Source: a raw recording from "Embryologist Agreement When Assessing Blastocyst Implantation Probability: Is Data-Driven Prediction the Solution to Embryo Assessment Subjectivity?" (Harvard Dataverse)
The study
The deposit holds 143 transmitted-light time-lapse recordings, each of one human IVF embryo in a microwell. Its spreadsheets show that embryologists and a model graded the videos for implantation probability. There are no treatment or control groups.

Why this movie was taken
It is one of the recordings assembled for that grading and was not chosen for what it shows, so it may be uneventful. It shows one living embryo in a round culture microwell of a time-lapse incubator (EmbryoScope-type, inferred). Grey is label-free transmitted light at a single focal plane, so out-of-focus parts are unclear; the large ring is the well wall. 468 frames, about 15 min apart (slightly uneven), run from 0.5 to 117.3 h on the instrument's clock; frame 100 = 25.2 h, 200 = 50.3 h, 300 = 75.3 h, 400 = 100.3 h. Clock zero is inferred to be insemination. Pixel size, insemination method, culture conditions, grade and outcome are not given. No stimulus or treatment is recorded. Made from compressed video, shrunk to 360 px, corner labels blanked, one fixed linear contrast, no registration; abrupt whole-field changes of position, focus or brightness are probably from the instrument or dish handling.

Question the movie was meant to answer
How does this embryo's appearance change during culture, and when, as a basis for judging its implantation probability?

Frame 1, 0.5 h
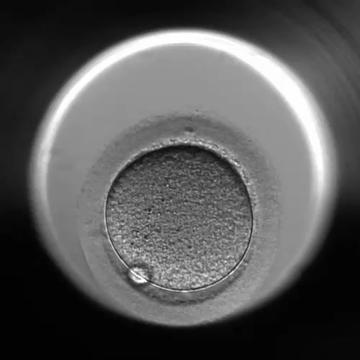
The system is a single human egg at the very start of development, with everything it needs for the first days already stored in its cytoplasm. The cell is one smooth sphere packed with fine granules, mostly organelles such as mitochondria and vesicles. Around it lies the zona pellucida, the thick glycoprotein coat seen as a pale halo, separated from the egg by a narrow perivitelline space that holds granular material along one side. The small refractile body at the egg's margin is probably the first polar body, which would mean an egg arrested at metaphase II.

In human embryos generally, sperm-triggered calcium oscillations release that arrest, a second polar body is extruded, and two pronuclei form and break down before the first mitosis. Cleavage without growth follows, initially on maternal RNA and protein, with major genome activation around the 4- to 8-cell stage, then compaction and blastocyst formation. The movie asks which of these steps this embryo reaches, and when, as clues to implantation potential.

At 0.5 h no pronuclei or cleavage furrow are visible, as expected so soon after insemination. Fertilization therefore cannot be confirmed yet. The absence of surrounding cumulus cells suggests the egg was stripped for sperm injection, though the method is not recorded.

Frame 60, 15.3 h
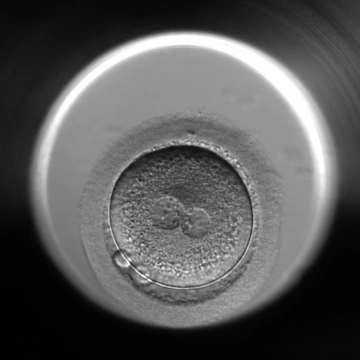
The egg has been activated and now looks like a normally fertilized zygote. At 2.0 h a second small body appears beside the first, most likely the second polar body. This supports the earlier metaphase II reading and indicates that meiosis has finished.

One pronucleus becomes visible at about 6.3 h and both by 7.0 h, already close together. They then enlarge, become sharper and shift toward the cell centre, lying against each other by about 9 h. In human zygotes generally, a sperm-derived microtubule aster and dynein draw the parental genomes together while each replicates its DNA. The small bodies inside are probably nucleolar precursors; in the smaller pronucleus several lie toward its partner. Parental identity cannot be assigned from size alone.

Granular organelles also withdraw from the cortex between 8.0 and 15.3 h, leaving a clearer rim. Such a halo is common in human zygotes and is taken as a sign of microtubule-organised transport toward the centre (PMC8620661). Both pronuclear envelopes remain intact at 15.3 h, so the first mitosis has not begun.

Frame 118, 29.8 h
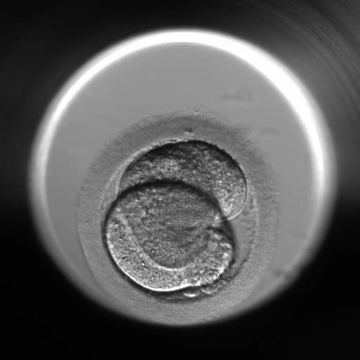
The zygote has completed its first mitosis and is now a two-cell embryo. The pronuclei stay apposed through 23.3 h, and by 22.5 h the nucleolar precursors in the larger one lie mostly toward its partner. In human zygotes, such clustering marks chromosomes gathering at the shared interface, which helps the spindle capture both genomes.

Both pronuclei fade at 23.5 h and are gone by 23.8 h, showing that their envelopes have probably broken down as CDK1 activity rose. The clear rim refills with granules earlier, by about 22.5 h, while both envelopes are still visible, so the interphase array holding organelles centrally probably loosens before mitotic entry. The spindle itself is not resolved.

By 26.5 h, about 3 h after envelope loss, an actomyosin ring has presumably split the cell into two roughly equal blastomeres, on a timing typical of human embryos. The front blastomere's surface then ruffles, and between 28.5 and 29.5 h it pushes out a broad, notched lobe that is largely drawn back by 29.8 h without pinching off, probably a cortical contraction rather than another cleavage. The cells also shift within the zona, and the inner arc is their overlap, not a nucleus. Small bodies beside them may be polar bodies or minor fragments. Daughter nuclei are not clearly visible, so equal chromosome segregation cannot be judged.

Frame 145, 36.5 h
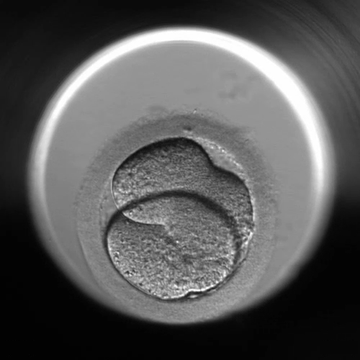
The embryo has entered its second round of division, with one blastomere dividing ahead of its sister. From 31.0 to 35.5 h both cells stay rounded and uncleaved, probably replicating DNA and then preparing for mitosis. The leading cell's cytoplasm loses its faint central patch and looks more evenly granular by 35.5 h, which may reflect nuclear envelope breakdown and organelle redistribution, though no nucleus is resolved.

By 36.5 h that cell has elongated and indents on its outer side and on the edge overlapping its sister. These opposed indentations fit an actomyosin ring positioned by the anaphase spindle, but separation is not yet evident. The sister remains unfurrowed, so the divisions are asynchronous; modest asynchrony is common in human embryos.

Roughly 10 h after the first cleavage, this timing argues against a premature division straight to three cells. The bumps left along the sister's margin where its lobe withdrew become less prominent after 29.8 h, probably as its post-cytokinesis cortex relaxes.

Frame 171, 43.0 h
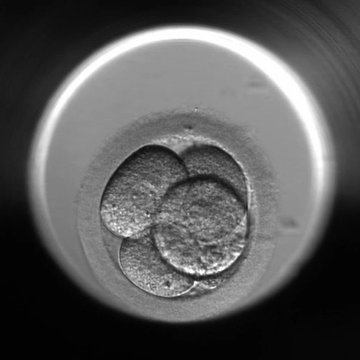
The embryo has finished its second round of cleavage and is now a four-cell embryo in interphase. The leading blastomere separates and its sister also divides by 37.5 h, so the asynchrony noted at 36.5 h lasted roughly an hour or less. Such a short gap and this timing are typical of human embryos that cleave normally.

The four cells overlap at different depths, with one lying in front of the others, which fits a roughly tetrahedral packing. This probably arises because the two second-division spindles were oriented differently and the daughters then settled within the zona. They shift mostly until 39.8 h and afterwards hold their positions. Their visible outlines suggest similar sizes, with only a few small bodies beside the lower cells, either polar bodies or minor fragments.

A faint round outline in one blastomere at 40.8 h is probably a re-formed nucleus, suggesting DNA replication or gap phase. No new furrow appears by 43.0 h. Genome activation, expected around this stage, cannot be seen here.

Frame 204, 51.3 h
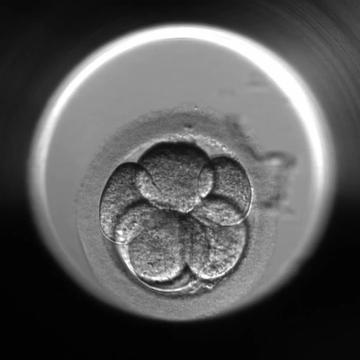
The embryo has gone through much of its third round of cleavage and now has at least six blastomeres, probably seven, as overlapping layers hide some cells. From 43.0 to 47.0 h the four cells barely move, consistent with DNA replication and gap phase. A faint central patch in the upper left blastomere at 47.0 h, probably its nucleus, is gone by 48.5 h, when the cytoplasm looks evenly granular. This suggests nuclear envelope breakdown on mitotic entry, and the same cell is the first to split, at 49.0 h.

The large front cell follows at 49.5 h, and the rear cell beside them has probably divided by 50.5 h, while a deep lower cell stays whole. The round thus begins about 12 h after the four-cell stage formed, an interval that argues for a full cell cycle, and its cells divide in sequence rather than together. The daughters then shift quickly by 51.3 h, probably as cortical tension relaxes and they repack within the zona.

Little new fragmentation is visible, so cytoplasm has mostly gone to the daughters. Their rounded, distinct borders show that compaction, which depends on E-cadherin adhesion and actomyosin contractility, has not begun.

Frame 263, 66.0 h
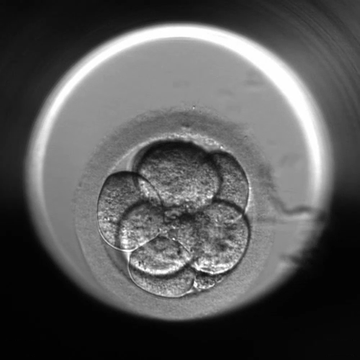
The embryo finishes its third round of cleavage and then enters a long pause as a probable eight-cell embryo. At about 52.3 h the deep lower blastomere, the one four-cell-stage cell still whole, gives way to a smaller rounded cell against the zona, most simply a daughter whose partner lies deep near the centre. This last division comes about 3 h after the first of the round, so the cycles had drifted moderately out of step. Seven outlines can be followed and an eighth cell may lie deep. The uppermost cell remains the largest, so unequal cleavage is possible.

From 53.8 to 66.0 h no further cleavage is evident and the cells nearly hold their positions. In human embryos a longer interphase here is common, as the embryo relies increasingly on its own transcripts; the movie cannot show that transition.

Several lower cells look more mottled by 66.0 h, perhaps from organelle rearrangement, although focus could contribute. Some contacts among the lower cells straighten slightly, possibly through early adhesion, but rounded outer borders show compaction has not begun, which is not yet late. Small bodies among the central cells and beside the lowest one suggest limited fragmentation.

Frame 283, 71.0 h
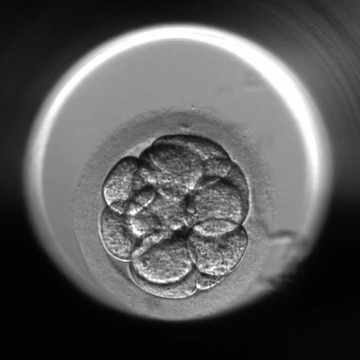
The embryo ends its long interphase and enters the fourth round of cleavage, in a loosely synchronized burst. Until 68.5 h the cells barely move, though the uppermost one becomes more evenly granular, which may mark nuclear envelope breakdown. The large cell at the lower right divides at 68.8 h and the uppermost at 69.0 h. The left cell follows, with two daughters distinct by 69.5 h, and by 71.0 h the rounded central front cell also appears to have split. At least ten cells are now likely, but overlap prevents an exact count.

The pause of roughly 16 h since the last third-round division fits a full cycle with longer gap phases, and resumed division shows the embryo has not arrested there. In human embryos, passing this stage generally depends on embryonic transcription, so activation has probably occurred.

By 71.0 h several upper borders look flatter and less distinct, perhaps from daughters repacking or early adhesion. Many outlines remain rounded, so compaction is not established.

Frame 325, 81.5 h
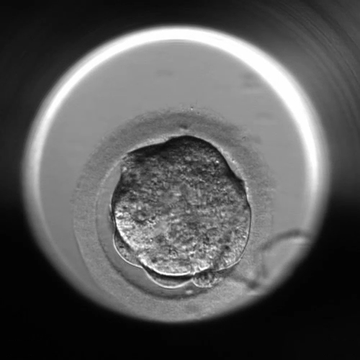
The embryo finishes most of its fourth round of cleavage and then compacts, turning separate blastomeres into a morula. By 74.5 h the large lowest cell, undivided at 72.8 h, has been replaced by smaller ones, bringing the count to probably 12 to 16. The cells are distinctly rounded from 72.8 to 76.3 h, so the flattened borders at 71.0 h were more likely repacking than early adhesion.

Contacts broaden slightly by 78.0 h and clearly by 79.8 h. By 81.5 h most boundaries are lost, the outer edge is smoother and the mass has pulled away from part of the zona. In human embryos, compaction is driven mainly by rising actomyosin tension at outer cell surfaces, with E-cadherin holding cells together; the same is probably happening here.

Shallow domes along the lower margin may be cells not yet drawn in. The granular body beside them, in the same place since at least 53.8 h, is probably an excluded fragment or polar body. Outer-cell polarity, expected around now, cannot be seen.

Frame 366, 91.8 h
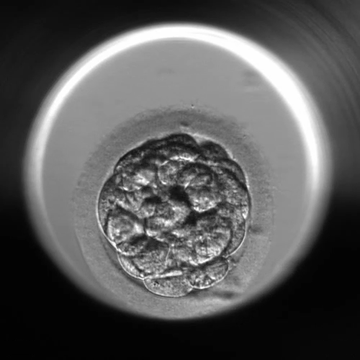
The compacted morula temporarily loosens, its cells divide again, and fluid spaces may be starting to form among them. Through 85.0 h most boundaries stay hidden, although the surface becomes lobed. By 86.5 h cells are rounded and distinct, one almost detached at the upper margin. Cells entering mitosis stiffen their cortex and weaken adhesions, so a fifth cleavage round, about 12 to 17 h after divisions of the fourth, probably drives this decompaction.

Contacts partly re-form by 88.3 h, drawing the upper cell back, so adhesion was not lost. Smaller outlines at 90.0 and 91.8 h support further division, but overlap prevents a count.

By 91.8 h the mass fills more of the zona and dark clefts separate central cells. These could be early fluid pockets, pumped by outer-cell Na⁺/K⁺-ATPase behind tight junctions, or simply gaps between rounded cells. No single blastocoel is visible, and the bulging lowest cells may not be integrated.

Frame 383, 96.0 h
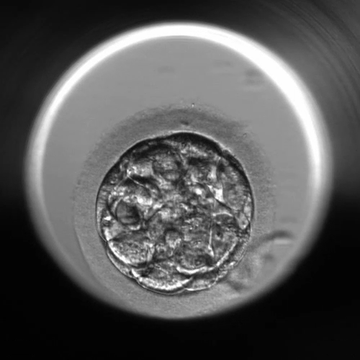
The embryo is re-compacting and beginning to cavitate, with its outer cells sealing into an epithelium. The clearest sign is a smooth, angular pocket between cells on the left flank, which opens by 93.3 h and enlarges through 95.3 h. It is probably fluid, drawn in osmotically as outer cells pump Na⁺ behind tightening junctions. By 96.0 h only a smaller round profile remains there; the pocket may have shrunk, been filled by a neighbouring cell, or left the focal plane. In mouse embryos, small fluid pockets pass fluid to one another until one blastocoel dominates; that could be happening here, but no dominant cavity is visible yet.

The dark central clefts at 91.8 h close by about 95 h, so they were more likely gaps between rounded cells. Meanwhile the upper surface smooths and the lowest cells flatten against the mass, suggesting they are being integrated, probably into early trophectoderm. The large lower-right cell gives way to smaller outlines by 95.3 h, possibly through division.

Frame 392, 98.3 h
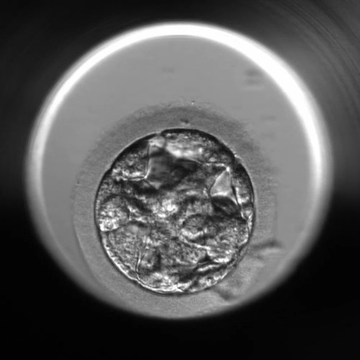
The embryo is now clearly cavitating, with fluid collecting in several pockets between its cells. A small angular pocket opens near the lower left flank at 97.0 h, enlarges by 97.5 h and has largely collapsed by 98.0 h. Meanwhile a larger one appears beneath the upper cells by 97.5 h and widens through 98.3 h, and another opens on the right flank by 98.0 h. This turnover fits the idea that small pockets empty into larger ones, as pressure differences and contractility do in mouse embryos, although cells moving through the focal plane could mimic some of it.

Several pockets have smooth, taut walls meeting at sharp corners, as expected if fluid pressure is prising adhesive contacts apart behind tight junctions. The uppermost cells become thinner over their pocket and the lobed outer edge smooths against the zona, suggesting that they are spreading into trophectoderm. The upper pocket leads, but no single blastocoel or inner cell mass is yet distinguishable.

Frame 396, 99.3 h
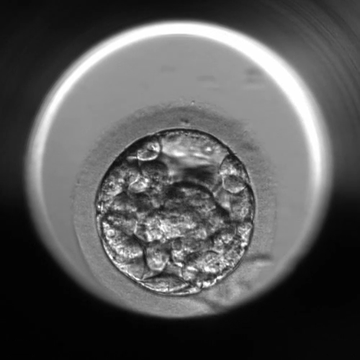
The embryo continues to cavitate, and the pocket beneath its uppermost cells is becoming the leading candidate for the blastocoel. From 98.3 to 99.3 h this pocket loses its sharp left corner and broadens into a clear space between rounded cells on either flank, with the central cells bulging up as a smooth dome below. Over the same hour the right-flank pocket shrinks as rounded profiles appear above it. Its fluid may have drained into the larger space, as the coarsening idea predicts, but intruding cells or a shift in focal plane could explain the loss.

Coarsening is not complete: new angular gaps open around a drop-shaped cell near the lower left edge by 99.0 h, so fluid is probably still entering at several sites. The small rounded profiles beside the upper pocket could be dividing cells, blebs or vesicles.

The outer notches smooth out, fitting spreading trophectoderm. The zona has not clearly thinned, so expansion has not begun, and the central cells cannot yet be called inner cell mass.

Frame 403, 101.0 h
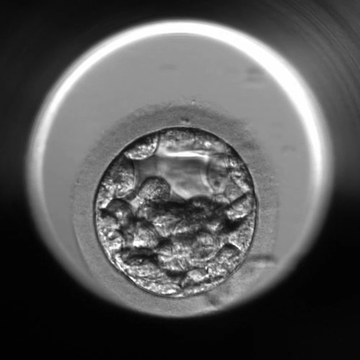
The embryo now has one dominant cavity, best read as its early blastocoel. The space beneath the uppermost cells deepens as the central dome flattens by 99.8 to 100.0 h. From 100.5 h it also spreads left, parting a rounded cell on its floor from the flank cells. Continued ion-driven fluid entry behind sealed junctions probably powers this, and the uppermost cells stretch over the cavity as presumptive trophectoderm.

The remaining right-flank gap closes by 100.5 h while the main cavity grows, supporting drainage into it, although bulging neighbours could also fill the gap. New clefts nevertheless open in the lower left and lower right by 100.8 h, so smaller pockets still form and the cells keep rearranging.

The embryo's outline widens only marginally and the zona remains thick, so any expansion is just beginning. The rounded floor cell might be an inner, dividing or poorly integrated cell; with loosely packed cells still filling the lower half, no inner cell mass is identifiable.

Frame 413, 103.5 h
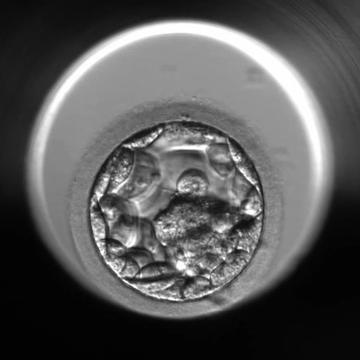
The embryo is now an expanding early blastocyst, and its inner cells are drawing together into a probable inner cell mass. The blastocoel extends down the left side: a gap opens there by 101.5 to 101.8 h, and by 103.5 h clear space separates a dense lower-right clump from the left flank cells. Fluid pressure is probably peeling weak contacts apart, while adhesion and contractility hold the clump together. Its lineage cannot be confirmed without markers.

The embryo widens by roughly 7 to 8%, and the zona begins to thin slightly, so expansion has started. Upper-left and upper-right wall cells flatten into thin crescents, as expected of trophectoderm stretched by the cavity; lower-left cells remain rounded.

The rounded floor cell moves with the clump toward the centre and stays attached, favouring an inner or loosely integrated cell. From 102.3 h a fine strand links this region to the left wall, probably a membrane tether or cytoplasmic string left as the contacts separated.

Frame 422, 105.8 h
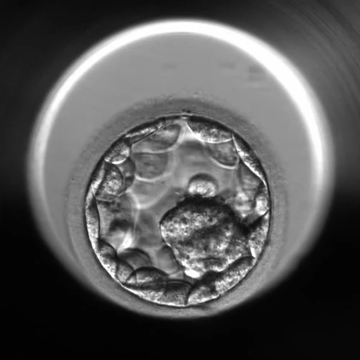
The blastocyst keeps expanding while its wall cells multiply and its inner cell mass tightens. The embryo widens by roughly another 6% and the zona thins a little more, so ion-driven fluid entry is probably still outpacing leakage across the sealed trophectoderm.

Between 105.0 and 105.5 h the long uppermost wall cell is replaced by two shorter profiles meeting at a clear notch, and the elongated upper-left cell also gives way to smaller ones. Both changes fit trophectoderm divisions, which would supply cells for the stretching wall, although no furrow was caught. A nearby profile goes from spread to rounded by 104.3 h and then enlarges, perhaps through mitotic rounding or movement through focus.

The inner clump develops a smoother edge and blurred internal boundaries, and separates further from the lower wall while staying attached on the right. Adhesion and cortical tension are probably compacting it, strengthening its reading as inner cell mass. The rounded cell remains on its surface. Only a short, faintly beaded length of the strand is now in view beside it; the rest may have retracted or left the focal plane.

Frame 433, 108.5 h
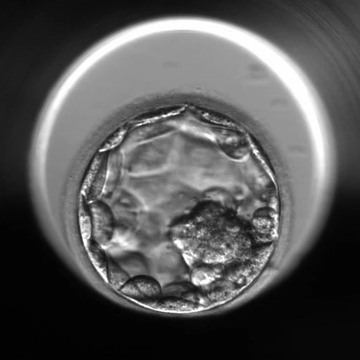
The blastocyst expands faster, stretching its trophectoderm thinner while the inner cell mass settles against the wall. The embryo widens by another 8% or so and the zona thins further, so fluid entry still exceeds leakage with no collapse. The upper wall cells flatten into narrow strips, and the outline is slightly tented where two of them meet. That may be a junction adhering to the zona or a local weak point, but no cells have herniated.

On the left wall, one rounded profile at 107.0 h is followed by two by 107.5 h, fitting a trophectoderm division. Two small rounded cells beside the inner cell mass by 108.5 h may be another daughter pair.

The gap between the inner cell mass and lower-right wall largely closes by 108.0 h as the wall cells there flatten, probably forming a broader contact with polar trophectoderm. The clump looks more compact but its surface turns rougher. The rounded cell above it fades, perhaps flattening, joining the clump or leaving focus. The fine strand beside it reaches well into the cavity again by 106.8 to 107.0 h, carrying small beads, so it had not broken at 105.8 h and is a lasting tether or cytoplasmic string.

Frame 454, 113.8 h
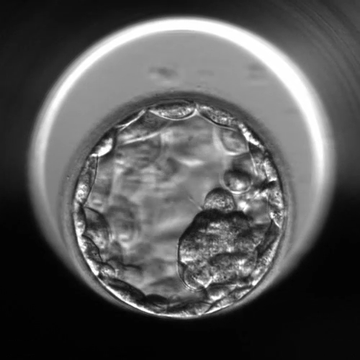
The blastocyst keeps growing until 112.0 h and then contracts abruptly, the first clear interruption of its expansion. It widens by about 10% from 108.5 h, then by 112.3 h the whole wall has pulled inward, losing about 4% of its diameter, roughly a tenth of its volume. A smaller inward step follows at 113.3 h, leaving a net gain of about 5%. Fluid probably escaped through briefly loosened junctions under rising wall and zona resistance; contractions of human blastocysts have been attributed to such leakage (PMC6993166). This loss is far below the more than 50% volume reduction scored as collapse (PMC6993169). The tented upper junction had smoothed by 110.3 h without herniation, arguing against hatching there.

The trophectoderm keeps remodelling. Rounded lower-left cells flatten by about 111 h, two rounded profiles near the upper right at 110.3 h may be new daughters, and lens-shaped upper wall cells become distinct by 112.0 h. As the embryo contracts, a rounded granular body appears at the wall beside the inner cell mass. It may be a dividing, shed or dying cell, and any link to the leak is a guess.

The inner cell mass loses its ragged surface from 112.0 h, probably through stronger cohesion and surface tension. The rounded cell on it sharpens again, so its earlier fading was probably defocus. The beaded strand persists, and a second briefly bridges toward the wall above, gone by 112.0 h. These resemble the cytoplasmic strings of human blastocysts; signalling or simple tethering cannot be distinguished.

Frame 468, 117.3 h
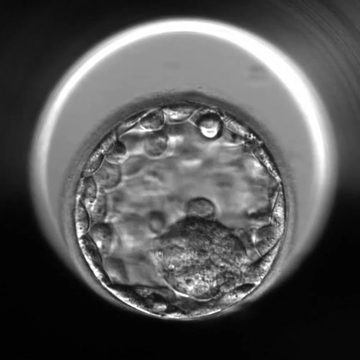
The blastocyst stops gaining size and reorganizes its tissue instead. Another small inward step at 114.0 h is followed by slow, partial refilling, so pumping and leakage now roughly balance. The cavity stays open and the zona shows no breach, so hatching has not begun.

The inner cell mass shifts from the lower-right wall toward the lowest wall, carrying the rounded cell with it, and looks broader by 117.3 h. The wall cells beneath it keep their places, so the embryo has probably not turned in this plane; the clump more likely slid or tilted along the trophectoderm, though changed focus may affect its apparent breadth. The beaded strand is gone by 115.0 h, either detached or out of plane.

From 115.5 h, more short, bulging cells line the upper and left wall. With the wall not turning, local division or rounding of trophectoderm is the likelier cause. The rounded granular body that lay beside the inner cell mass at 113.8 h travels up past the stationary wall, reaching the upper right by 114.8 h, and by 115.0 h looks smooth and refractile; it lies nearer the top by 116.8 h. Such free movement suggests a detached, probably dying or swelling cell rather than a bleb of the wall. The recording ends with an expanded, unhatched blastocyst; implantation remains unknown.

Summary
The egg supplies the cytoplasm, the zygote divides it without growing, and the resulting cells build a fluid-pumping epithelium around an inner clump. A second polar body probably appears at 2.0 h and two pronuclei by 7.0 h; the pronuclei disappear at about 23.5 h. The embryo has two cells by 26.5 h, four by 37.5 h and probably eight by about 52.5 h, after a third round that runs in sequence from 49.0 h. After a pause of roughly 16 h, it resumes cleavage at about 69 h and compacts between 78 and 81.5 h.

The morula loosens at about 86.5 h, probably while dividing, then re-forms contacts. Fluid pockets, presumably fed by ion pumping behind tight junctions, appear by 93.3 h, and one cavity dominates by 101.0 h. By 103.5 h an inner clump separates from the stretching wall. The embryo then expands to about 1.4 times the original egg diameter and thins the zona, until at 112.3 h it abruptly loses about 4% of its diameter; smaller inward steps follow at 113.3 and 114.0 h, and net growth stops. It ends at 117.3 h as an expanded, unhatched blastocyst with a probable inner cell mass and a many-celled trophectoderm.

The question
The movie answers the descriptive part clearly and the prognostic part only partly. It shows two pronuclei (7.0 to 23.5 h), roughly equal early cleavage (26.5 to 52.5 h) with little fragmentation, compaction by 81.5 h, a dominant cavity by 101.0 h and an expanded blastocyst by 117.3 h. In one IVF series, compaction within 94.9 h and a full blastocyst within 113.9 h went with more pregnancies (PMC6955590), and this embryo appears to meet both. Blastocyst contractions have been linked to aneuploidy and lower implantation (PMC6993166), but those here are small. Exact counts after four cells are limited by overlap in one focal plane. Chromosome content, lineage identity and endometrial receptivity are invisible, and no outcome is given, so implantation probability cannot be measured from this embryo alone.

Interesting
1. The morula loosens at about 86.5 h and re-forms contacts by 88.3 h. Mitotic rounding probably weakened adhesion temporarily; stress or incomplete compaction could also explain it. I am confident of the loosening, moderately of the cause. Live DNA and membrane imaging in donated embryos would show whether mitoses precede detachment.

2. Small cavities open and vanish between 93.3 and 101.0 h while one enlarges. This fits fluid draining into the dominant lumen, as in mouse, but intruding cells or focus could mimic it. Confidence is moderate. Volumetric imaging with an extracellular dye could test whether volume lost from one pocket appears in another.

3. Between 112.0 and 112.3 h the whole wall pulls inward, and a rounded body appears beside the inner cell mass that later travels along the wall and turns refractile. The contraction is certain; that shedding of this cell opened the leak is only a guess. Junction and membrane reporters at shorter intervals could show whether a gap opens where the cell leaves.

4. One apparently persistent rounded cell sits on the cavity floor, then on the inner cell mass, from about 99.5 to 117.3 h, beside a beaded strand visible from about 102.3 h until at least 114 h. It could be an unintegrated, dying or aneuploid cell, or early primitive endoderm. Its persistence is fairly certain, its identity unknown. Lineage markers (NANOG, GATA6, SOX17), a caspase reporter and single-cell sequencing could distinguish these.

